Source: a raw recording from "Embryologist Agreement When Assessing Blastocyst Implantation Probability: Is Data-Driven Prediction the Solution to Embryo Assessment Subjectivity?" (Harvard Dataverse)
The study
Time-lapse videos of single human IVF embryos were graded for implantation probability by embryologists and by a model. There are no treatment or control groups. This embryo's grade and outcome are not given.

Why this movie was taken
It is one recording of many, collected as material for grading and not chosen for any particular event, so it may be uneventful. One living human embryo sits in a round culture microwell of a time-lapse incubator (EmbryoScope-type, inferred). Grey is label-free transmitted light at one focal plane; there is no fluorescent marker. The large ring is the wall of the well. There are 477 frames, about 15.0 min apart, from 0.3 h to 119.3 h on the instrument's clock (frame 100 = 25.0 h, 200 = 50.0 h, 300 = 75.0 h, 400 = 100.0 h). Clock zero is not stated (inferred: insemination). No stimulus or treatment is recorded; insemination method and culture conditions are unknown. Pixel size is not recorded. The 696 source frames were resampled to even steps; a later part with no embryo in view was cut. Corner labels were blanked, the image was shrunk to 360 px with one fixed contrast, and frames were not registered. Abrupt whole-field changes of position, focus or brightness are probably instrumental.

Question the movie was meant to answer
How does this embryo change in appearance over the recording, and when does each visible change occur?

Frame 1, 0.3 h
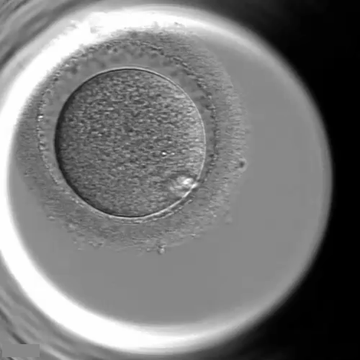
The system is a human egg at the very start of development, probably just after insemination. Inside the zona pellucida, a glycoprotein coat, a fertilised egg normally finishes meiosis II, extrudes a second polar body and forms maternal and paternal pronuclei. It then cleaves without overall growth, living first on maternal RNA, protein and mitochondria. In other human embryos, major genome activation comes around the four- to eight-cell stage, followed by compaction into a morula and, by about day 5, a fluid-filled blastocyst with inner cell mass and trophectoderm. The recording asks when this embryo makes each of those visible changes.

At 0.3 h it is still one undivided, nearly spherical cell with an intact, smooth membrane and evenly granular cytoplasm, the texture of densely packed organelles and inclusions. No pronuclei are visible, as expected this early, so fertilisation cannot be confirmed; nor is a polar body clear in this plane. The cell lies off-centre, against the coat on one side, leaving what is probably a wide perivitelline space with granular material along its outer limit. The fuzzy layer beyond is probably the zona. The absence of cumulus cells indicates denudation, which would suit ICSI but does not prove it. A refractile patch at the cortex may be a lipid-rich inclusion or an overlying polar body.

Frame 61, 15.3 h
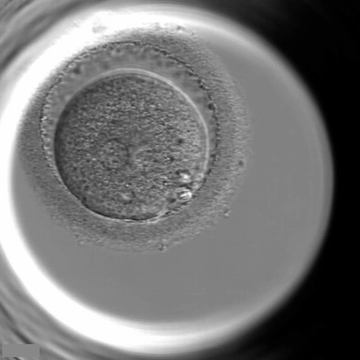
The egg has probably been fertilised and become a zygote: from about 14.3 h two faint, rounded outlines lie side by side near its centre, most likely the maternal and paternal pronuclei. By 15.3 h the left one is the clearer and contains small dark bodies that are probably nucleoli, too faint to count. No such outlines can be made out before about 14 h, although earlier pronuclei above or below this plane would be missed. In other human zygotes, sperm-triggered calcium oscillations drive exit from meiosis II, and a sperm aster of microtubules then draws the pronuclei together and organelles inward while DNA replicates. Here the cortex is already smoother than the granular centre by 6.5 h, which fits such inward movement.

The refractile patch is now better read as polar-body material than as a lipid inclusion. It rounded up by about 4 to 5 h, lay at the cell margin by 7.8 h, and appears as two bright bodies from about 11.5 h. These could be the first and second polar bodies, or fragments of one; extrusion itself was not resolved. The zygote remains undivided.

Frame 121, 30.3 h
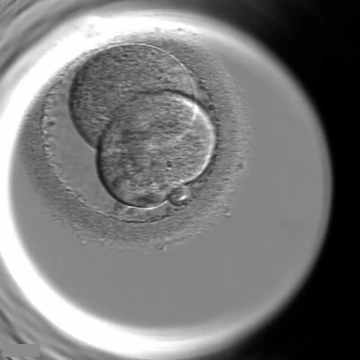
The zygote has completed its first mitosis and is now a two-cell embryo, so fertilisation is strongly supported. Two pronuclei remained side by side, with small internal bodies that are probably nucleoli, and were closely apposed from about 22.8 h. Coarser granules lay in a broad zone around them, leaving the cortex smoother.

Both pronuclei were still present at 24.0 h and had vanished at 24.3 h while the cell was still round. The centre then turned smooth while the outer granules stayed coarse. This fits CDK1-driven envelope breakdown and a spindle that keeps large organelles out of the middle as it captures both parental chromosome sets. The cell was still single at 26.3 h and was two by 26.5 h, about two and a quarter hours after breakdown, so an actomyosin ring probably closed within a quarter of an hour.

The two blastomeres look similar in size and overlap in depth. Between 27.0 and 28.0 h small blebs or fragments appear at the lower pole of one of them, next to the polar bodies, and its cytoplasm there turns coarser. By 30.3 h the blastomeres have shifted inside the coat, one now close to its inner edge. Nuclei are not clearly visible, and neither cell has divided again.

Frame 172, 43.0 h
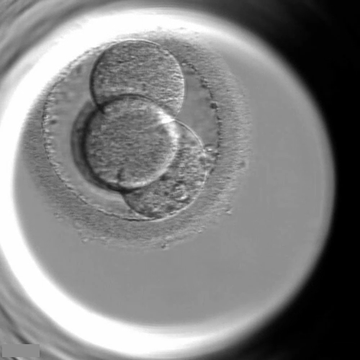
The embryo has completed its second round of cleavage and is now at the four-cell stage. The two blastomeres kept their shape through 39.3 h, a long, quiet interphase in which they were presumably replicating DNA and preparing spindles. The lower one divided first, between 39.3 and 39.5 h, giving a smooth round cell that now lies centrally and a coarser lower cell. The upper one lengthened at 39.8 h and had split by 40.0 h into the top cell and a left-hand cell, which then slid behind the central one. The first of these divisions came about 13 h after the first cleavage, and the two were about half an hour apart, so the sister cells stayed closely synchronised.

The clearest daughters are about three-quarters of the parental diameter, as expected when cytoplasm is halved without growth. By 43.0 h the central cell is rounder, consistent with cortical relaxation after cytokinesis, and the overlap suggests a roughly tetrahedral packing.

Small refractile bodies near the polar-body material at 38.8 h may be cytoplasmic fragments. Similar vesicles now lie in or over the coarser lower blastomere, the daughter that received the coarse pole of its mother. Nuclei are not discernible.

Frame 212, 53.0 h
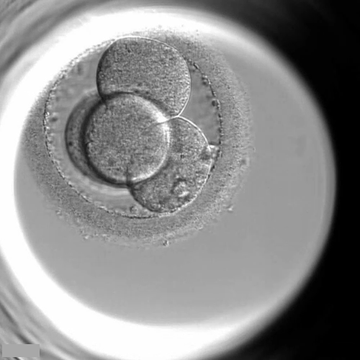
The embryo remains at the four-cell stage, with every blastomere apparently in the long interphase of its third cell cycle. No cell furrows or splits between 43.0 and 53.0 h, so at least 12 hours have passed since the last division was seen. In other human embryos this cycle commonly lasts about that long, so the pause alone does not indicate arrest. The cells are presumably copying DNA and, as maternal RNA is depleted, approaching major genome activation, neither of which is visible here.

The blastomeres slowly settle against one another. The cell behind the central one emerges as a wider, sharper crescent containing granules, which strengthens the four-cell count. The junction between the upper and lower blastomeres also shows more clearly through the central cell. This is probably slow repositioning and adhesion; the outlines stay rounded and distinct, so it is not compaction.

The lower blastomere keeps its vesicle-like bodies, suggesting a stable inclusion or overlying fragments. Nuclei remain unresolved.

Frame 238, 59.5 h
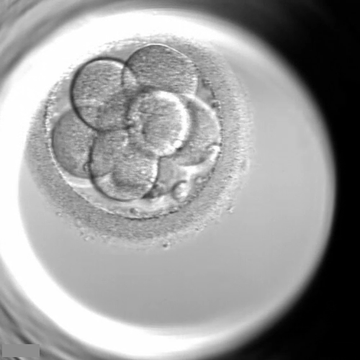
The embryo has ended its long four-cell interphase and passed rapidly through its third cleavage round, reaching eight cells. All four blastomeres stay undivided through 57.0 h. By 57.3 h the upper one is pinched by a furrow, presumably an actomyosin ring cutting between separated chromosome sets, and new outlines seen through the central cell show the rear blastomere dividing with it; these two are sisters. The central cell stretches and has split by 57.8 h into two round daughters side by side. Its own sister, the lower vesicle-bearing cell, is still whole at 58.5 h and is two by 58.8 h. The round thus takes about an hour and a half, with one sister pair in step and the other about an hour apart, which fits lineages with slightly different cycle lengths.

Seven blastomeres are distinct at 58.8 h, and the eighth, the second daughter of the rear cell, shows only in part beneath the upper-left and central cells. By 59.5 h one daughter of the lower cell has moved into the outline of its left-hand neighbour, leaving six outlines easy to see. Their smaller size fits cleavage without growth, and their rounded outlines show no compaction. The refractile vesicles stay behind in the perivitelline space as that daughter moves away, favouring overlying fragments over the stable inclusion considered earlier.

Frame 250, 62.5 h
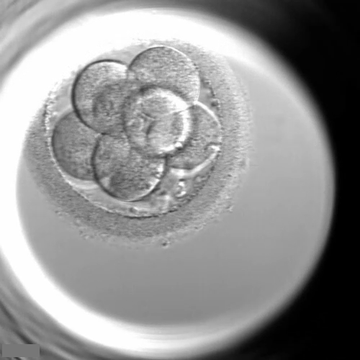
The embryo has paused after its third cleavage round and is in early interphase at eight cells, with the new blastomeres relaxing and settling together. No further furrow or split appears between 59.5 and 62.5 h. The central cell changes most by 61 h, becoming broader and rounder, as expected when cortical actomyosin tension evens out after cytokinesis. The lower cell also widens slightly.

Contacts between neighbours become clearer. From about 60.5 h the boundary between the upper-right and right blastomeres is a sharp line visible through the central cell, and the two upper cells overlap less, meeting along a short edge. This probably combines repositioning with early cadherin-based adhesion; the scalloped outer outline shows that compaction has not begun.

Six blastomeres remain easy to separate. A rounded outline that spreads beneath the upper-left cell from about 60 h is most likely the seventh, the rear cell's second daughter, moving out from under the central cell, rather than a re-formed nucleus. The dark, granular region within the lower cell's outline is the eighth, which moved there at the end of the cleavage round. Fragments persist in the perivitelline space.

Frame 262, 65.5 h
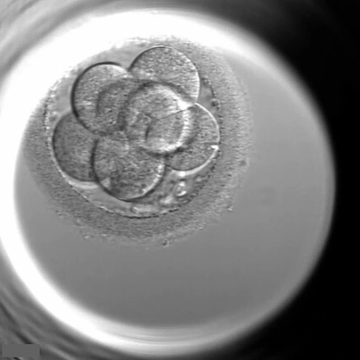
The embryo stays in interphase at eight cells, its blastomeres undivided and slowly settling against one another. No cell rounds up, furrows or splits between 62.5 and 65.5 h, nearly seven hours after the last visible division. This pause is normal at the eight-cell stage in other human embryos, where the cells copy DNA and the embryonic genome becomes strongly active; neither process can be seen here.

The clearest change lies between the upper-left and central cells. The rounded outline beneath the upper-left cell becomes, by about 64 to 65.5 h, a broad arc that continues past that cell's edge toward the central cell. This is the profile expected of the overlapping seventh blastomere as it settles between its neighbours. The eighth remains a darker, granular region within the outline of the lower cell.

Angular contact lines persist through the central cell, consistent with neighbours pressed together at depth. The outer outline is still deeply scalloped, so compaction has not begun, and the fragments remain in the perivitelline space.

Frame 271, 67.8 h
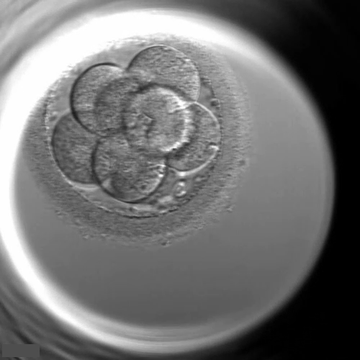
The embryo remains in interphase at eight cells, roughly nine hours after its last visible division, with only slow rearrangement of contacts. No blastomere furrows or splits, so the cells are probably still in the long cycle during which, in other human embryos, embryonic transcription takes over from maternal RNA.

The seventh blastomere, lying between the upper-left and central cells, now has a fuller, darker rounded outline that continues beyond its neighbour's edge. The sharp contact line between the upper-right and right blastomeres, which ran well across the central cell at 65.5 h, is visible only as a short stub by 67.8 h. Those cells have probably shifted or changed their tilt relative to each other, although a small focus change could also hide the line. The angular contacts deeper under the central cell persist.

Cell outlines stay round and deeply scalloped, so cortical tension still outweighs adhesion and compaction has not begun.

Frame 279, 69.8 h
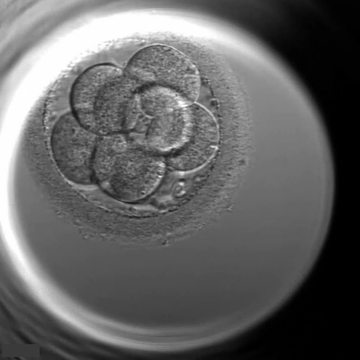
The embryo stays at eight cells, some eleven hours after its last visible division, while its blastomeres slowly extend and rearrange their contacts. Between 67.8 and 69.8 h the junctions seen through the central cell change from a short, angular patch into long curved edges, and small angular spaces open to view where several cells meet. Because these edges develop gradually while the central cell's outline stays round, they are more likely the borders of underlying neighbours, probably the upper-right and right blastomeres, than a cleavage furrow, though division of the central cell cannot be excluded in this single plane. Cadherin adhesion and actomyosin remodelling are probably involved, but slight repositioning in depth could also sharpen the edges.

The seventh blastomere now shows a clearer inner border, and the eighth remains a darker, granular region overlapping the lower cell. The scalloped outer profile persists, so compaction has not visibly begun.

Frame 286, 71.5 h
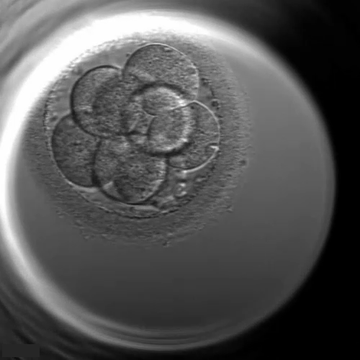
The embryo remains in its long interphase at eight cells, now nearly thirteen hours after its last visible division. No blastomere rounds up, furrows or splits between 69.8 and 71.5 h. A cycle this long is ordinary at this stage in other human embryos, so it does not suggest arrest.

The main change is in the contacts beneath the central cell. The right blastomere's edge again continues as a thin, sharp line into the central cell's outline, while the curved borders there persist and the central cell stays round. This strengthens the view that these borders belong to the underlying upper-right and right blastomeres rather than to a cleavage furrow. The small angular spaces where several cells meet look less distinct, perhaps because the cells are pressing closer, although softened image detail could also hide them.

The eighth cell, within the lower cell's outline, has a slightly clearer edge. The scalloped outer profile shows that compaction has not begun.

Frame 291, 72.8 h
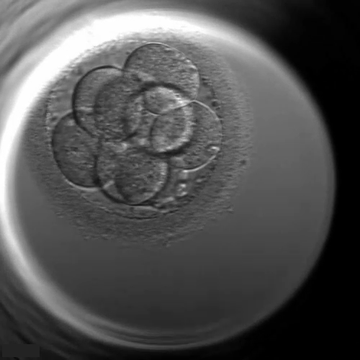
The embryo is still in its long interphase at eight cells, about fourteen hours after its last visible division, and its blastomeres are slowly settling together without any cell furrowing or splitting. The main change is around the upper-left blastomere. From about 71.8 h its lower margin, where it overlaps the left cell, becomes thinner and straighter and fades, while the seventh cell beside it shows a more complete rounded border and a lens-shaped overlap with the central cell. These neighbours may be shifting in depth and pressing closer. However, the light across the whole well is falling steadily at the same time, which could thin a shaded margin by itself, so lowered cortical tension at this contact is only a guess.

The eighth blastomere, within the lower cell's outline, now has a smoother, rounded inner border. The borders beneath the central cell hold their arrangement, further weakening the idea of a cleavage furrow there. Outer outlines remain deeply scalloped, so any closer contact is local and compaction has not visibly begun.

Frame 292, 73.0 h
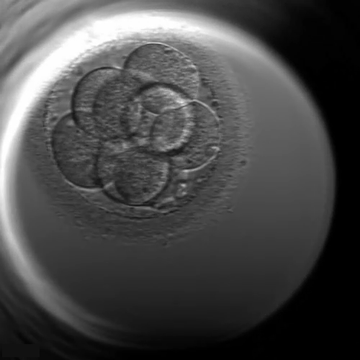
The embryo did not visibly change its cell number or stage in these 15 minutes: it remains in interphase at eight cells, roughly 14 hours after its last visible division. No blastomere rounds up, pinches or splits, and the outer profile stays deeply scalloped, so neither a fourth cleavage round nor compaction has visibly begun.

The lower cell's upper margin, facing the middle of the embryo, is a little clearer, and the borders beneath the central cell look slightly broader. Lighting across the whole well shifted at the same time, so these small differences cannot be taken as new adhesion or movement. The seventh and eighth blastomeres keep their outlines, and the fragments stay in the perivitelline space.

The stability suggests that contacts are changing slowly, while the cells probably continue DNA replication or G2 preparation and embryonic transcription, none of which can be seen here.

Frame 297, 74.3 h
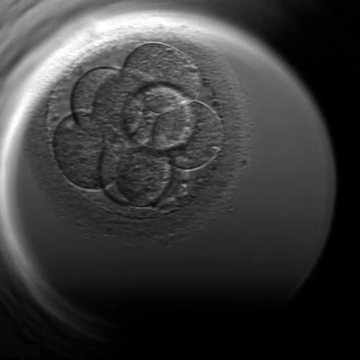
The embryo stays in interphase at eight cells, about 15.5 hours after its last visible division, with no reliable change in its contacts. No blastomere visibly furrows or splits. The bright, narrow gap where the lower, left and seventh cells meet looks fainter from about 74.0 h, and the border between the left and lower cells seems to reach further toward the embryo's centre. Neighbours pressing together through cadherin adhesion could do this, but the light over the well is still falling, most strongly on that side, and the left cell overlaps the lower one in depth, so the fainter gap does not show that a contact has grown.

The central cell's margin facing the seventh cell looks like a fuller, more continuous arc. This is probably the edge of the lens-shaped overlap between those two cells rather than spreading of the central cell. The borders beneath it keep their arrangement, again favouring underlying cells over a furrow.

The outer profile stays deeply scalloped, so compaction is not yet visible.

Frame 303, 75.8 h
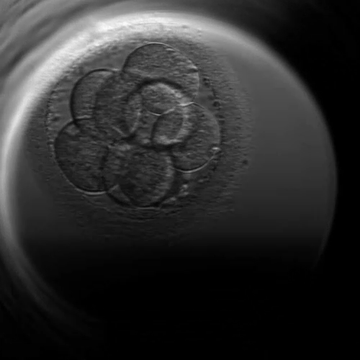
The embryo remains in interphase at eight cells, roughly 17 hours after its last visible division, as its blastomeres slowly repack in depth. None furrows or splits. The seventh cell's edge gradually sharpens into a smooth curve running beneath or over the central cell, bounding a lens-shaped overlap. The bright gap where the lower, left and seventh cells meet, faint near 74.3 h, is plain again, so it had not closed.

The upper-right and right blastomeres also end in clean arcs within the central cell's outline, with a small angular space between neighbours. Three separate cell borders meeting there argue strongly against a furrow in the central cell. The dark, granular eighth cell looks broader and fuller beneath the lower cell's outline, perhaps from movement or a slight tilt.

Adhesion and cortical tension are probably adjusting these contacts, but the scalloped outer profile shows that compaction has not visibly begun.

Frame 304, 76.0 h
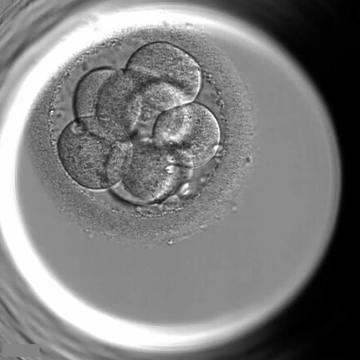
The embryo did not visibly change stage in these 15 minutes: it remains in interphase at eight cells, some 17 hours after its last visible division, with no blastomere furrowing and the outer profile still deeply scalloped. Lighting and focus changed abruptly across the whole well, so the fading of the central cell's margin is probably optical rather than fusion, spreading or compaction.

The new view confirms the cell count. The dark, granular eighth blastomere lies clearly over a wider, crescent-edged lower cell, and the seventh is plain between the upper-left and central cells. The right blastomere shows an almost complete rounded margin, meeting the upper one along only a short contact, so cortical tension probably still keeps the cells rounded.

The zona is now clear as a thick, granular coat with a beaded inner edge, confirming the earlier reading. Refractile fragments remain in the perivitelline space beside the lower and right cells; further bodies seen there were probably just out of focus before.

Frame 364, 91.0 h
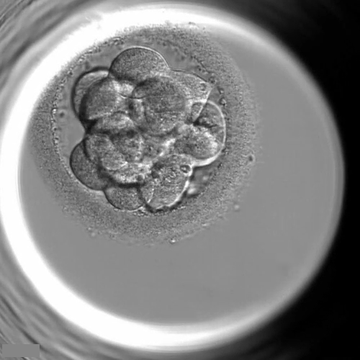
The embryo has resumed cleavage after about 25 hours in interphase, ruling out arrest at the eight-cell stage and leaving it with probably a dozen or more cells. Until 84.0 h the blastomeres only repack: the right cell slides inward over its neighbours, opening space beneath the zona and leaving a small vesicle at the margin. At 84.3 h the lower-left blastomere is furrowed and the top one is stretching, and by 84.5 h both have split, so spindles and contractile rings act almost together in cells on opposite sides. More smaller profiles replace large ones between 85.3 and 86.8 h. After a quieter spell of about two hours, a second burst of division and rearrangement runs from about 89.3 h to 91.0 h. Overlap prevents an exact count or lineage, and some small central bodies may be fragments.

Cell contacts broaden while this second burst is under way. Interior borders become harder to follow, and from about 90.0 h an upper-right cell is drawn out flat and angular rather than round. This suggests that cadherin adhesion and actomyosin are beginning compaction locally, though crowding and overlap contribute; the still-scalloped outline at 91.0 h shows it is incomplete.

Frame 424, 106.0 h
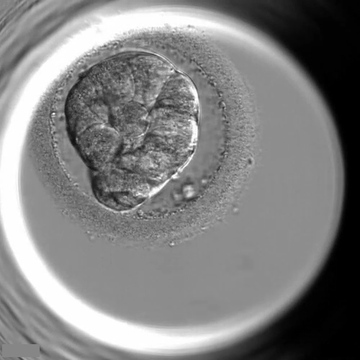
The embryo has compacted, formed a blastocoel and then lost it in a quick contraction. Between 91.0 and 93.5 h the separate blastomeres become a nearly seamless morula, presumably as E-cadherin contacts and cortical actomyosin flatten them together; two rounded cells at the left margin still protrude, but are largely drawn in by 96.0 h.

Small clefts in the centre from about 95.5 h are probably the first fluid pockets. Cell borders reappear by about 97 h, a clear cavity is open by 100.5 h, and it enlarges until about 103.5 h, with one outer cell stretched into a thin crescent, as expected of early trophectoderm. In other mammalian embryos, Na+/K+-ATPase draws in water while tight junctions hold it.

The cavity then shrinks from 103.8 h and is gone from view by 104.5 h, in under an hour. Cells in the left wall round up into several small profiles just as it shrinks, probably by dividing. The embryo ends about a tenth narrower, roughly a quarter less volume, so the loss is well short of the halving that one human time-lapse study required to call a collapse [PMC6993169]. Fluid probably escaped through a transient junctional leak, perhaps helped by division or contraction. At 106.0 h the crowded cells are drawn out toward one pole, leaving wide space beneath the zona. No inner cell mass is identifiable yet.

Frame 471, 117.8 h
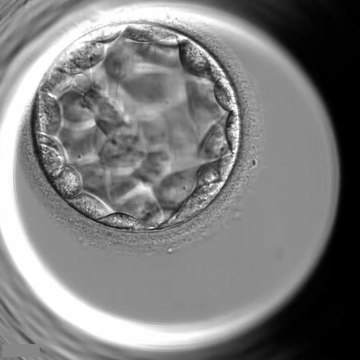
The embryo has recovered from its collapse and become an expanded blastocyst, which shows that its outer epithelium can seal and pump again. A cavity reopens at the lower pole by 107.0 h, bounded by one thin outer cell. The embryo regains its earlier width by about 109 h and nearly fills its coat by 111.8 h. By 117.8 h it is wider than the coat's original inner space, and the zona is stretched thinner but shows no breach. Ion transport probably draws in water while tight junctions hold the pressure.

The outer cells turn from thick wedges into a thin trophectoderm lining of many small profiles, consistent with both stretching and division. Rounder cells bulging inward at the lower left could be preparing to divide.

A granular cluster attached at the upper left projects into the cavity, clearest from 111.8 to 113.8 h. It then separates into an upper and a lower part, lies as one elongated body again by 117.3 h, and looks looser at 117.8 h. It is a candidate inner cell mass, although trophectoderm above or below the focal plane could look similar. Small round bodies beside it, present from about 107.5 h and clearest at 115.8 h, may be fragments or dying cells. The perivitelline fragments are no longer distinct, probably pressed against the zona.

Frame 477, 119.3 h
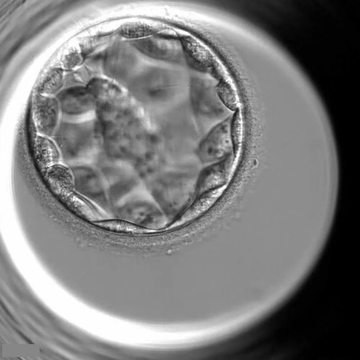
The blastocyst keeps expanding while its candidate inner cell mass changes from a loose to a coherent outline. At 117.8 h this tissue is a narrow strand leading to separate granular clumps; by 118.3 h the clumps have largely joined, and by 119.0 h they form a fuller, elongated mass with a continuous, domed border facing the cavity. Adhesion and actomyosin tension could be drawing its cells together. Because the mass had already looked like one elongated body at 117.3 h, the mass tilting or drifting through the focal plane explains the change at least as well. Its persistence modestly supports the inner cell mass reading.

Fine bridges between the mass and upper-left trophectoderm may be cytoplasmic strings, which were reported in about four-fifths of human embryos at the blastocyst stage [PMC10366360], or cell borders seen edge-on. The embryo widens by two or three percent, so fluid pumping probably still outpaces leakage. The zona stretches further without a breach, so hatching has not begun.

The rounded lower-left trophectoderm cell gains a darker profile over its inner part from 118.3 h and broadens at its base. No furrow is seen; an overlapping neighbour is the simplest reading, but a division in depth cannot be excluded. A small cell at the upper left rounds inward from 118.5 h, its purpose unclear.

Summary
The embryo divides its cytoplasm without growing, then joins its cells into a sealed, fluid-pumping epithelium. Two probable pronuclei lay together from about 14.3 h and vanished between 24.0 and 24.3 h. The zygote cleaved by 26.5 h, and its daughters divided in turn by 39.5 and 40.0 h. A staggered third round from 57.3 to 58.8 h made eight blastomeres. These repacked for about 25 hours without visible division, presumably while adhesion and cortical tension adjusted their contacts and embryonic transcription increased, which the movie cannot show.

Cleavage resumed at 84.3 h and came in two bursts, to about 86.8 h and from about 89.3 to 91.0 h. Compaction began locally by about 90 h and produced a nearly seamless morula by 93.5 h. Small clefts from 95.5 h became a clear cavity by 100.5 h, which was lost between 103.8 and 104.5 h and reopened by 107.0 h. Pumping and tight junctions then probably drove expansion. By 119.3 h a thin trophectoderm lined a stretched, unbreached zona and enclosed a candidate inner cell mass.

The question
The movie answers the question clearly for the main stages and partly for their details. The frames establish one undivided cell until 26.3 h, two cells by 26.5 h, four by 40.0 h, eight by 58.8 h, renewed cleavage from 84.3 h, a morula by 93.5 h, a clear cavity by 100.5 h, its loss by 104.5 h, its return by 107.0 h and an expanded blastocyst by 111.8 to 119.3 h. The first three cleavage rounds are timed to about a quarter of an hour; compaction and cavity formation are gradual and less exact. Overlap in one focal plane leaves counts and lineages unresolved after the eight-cell stage, and the seventh and eighth cells were partly hidden for much of the pause. Falling light between about 60 and 75.8 h makes small contact changes in that span unreliable. Inner cell mass identity, molecular causes and implantation potential cannot be read here.

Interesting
1. The embryo paused at eight cells for about 25 hours, then divided in two bursts within about seven hours. Two other embryos of the collection stayed quiet for roughly 14 and 20 hours after their third round, so a pause is usual but this one is long. It could mean a slow but shared cycle, perhaps linked to genome activation or a DNA-damage checkpoint. The pause is certain, its cause a guess. Live chromatin imaging in donated embryos, with EU labelling and γH2AX staining of stage-matched ones, would test it.

2. The blastocyst lost its first cavity in under an hour, reopened one about two and a half hours later and regained its width by about 109 h. Cells in the left wall rounded up as the cavity shrank, so a junction opened by division or contraction is plausible; reduced pumping alone would probably act more slowly. The cavity loss is nearly certain, its mechanism unknown. Fluorescent dextran leakage, membrane imaging and mild ROCK or Na+/K+-ATPase inhibition would separate them.

3. The candidate inner cell mass went from a strand and clumps at 117.8 h to a domed body by 119.0 h, with fine bridges to the trophectoderm. It had also looked joined at 117.3 h, so tilt or drift through the focal plane is at least as likely as active cohesion. Three-dimensional live imaging, then NANOG, GATA6 and actin staining, would test this.

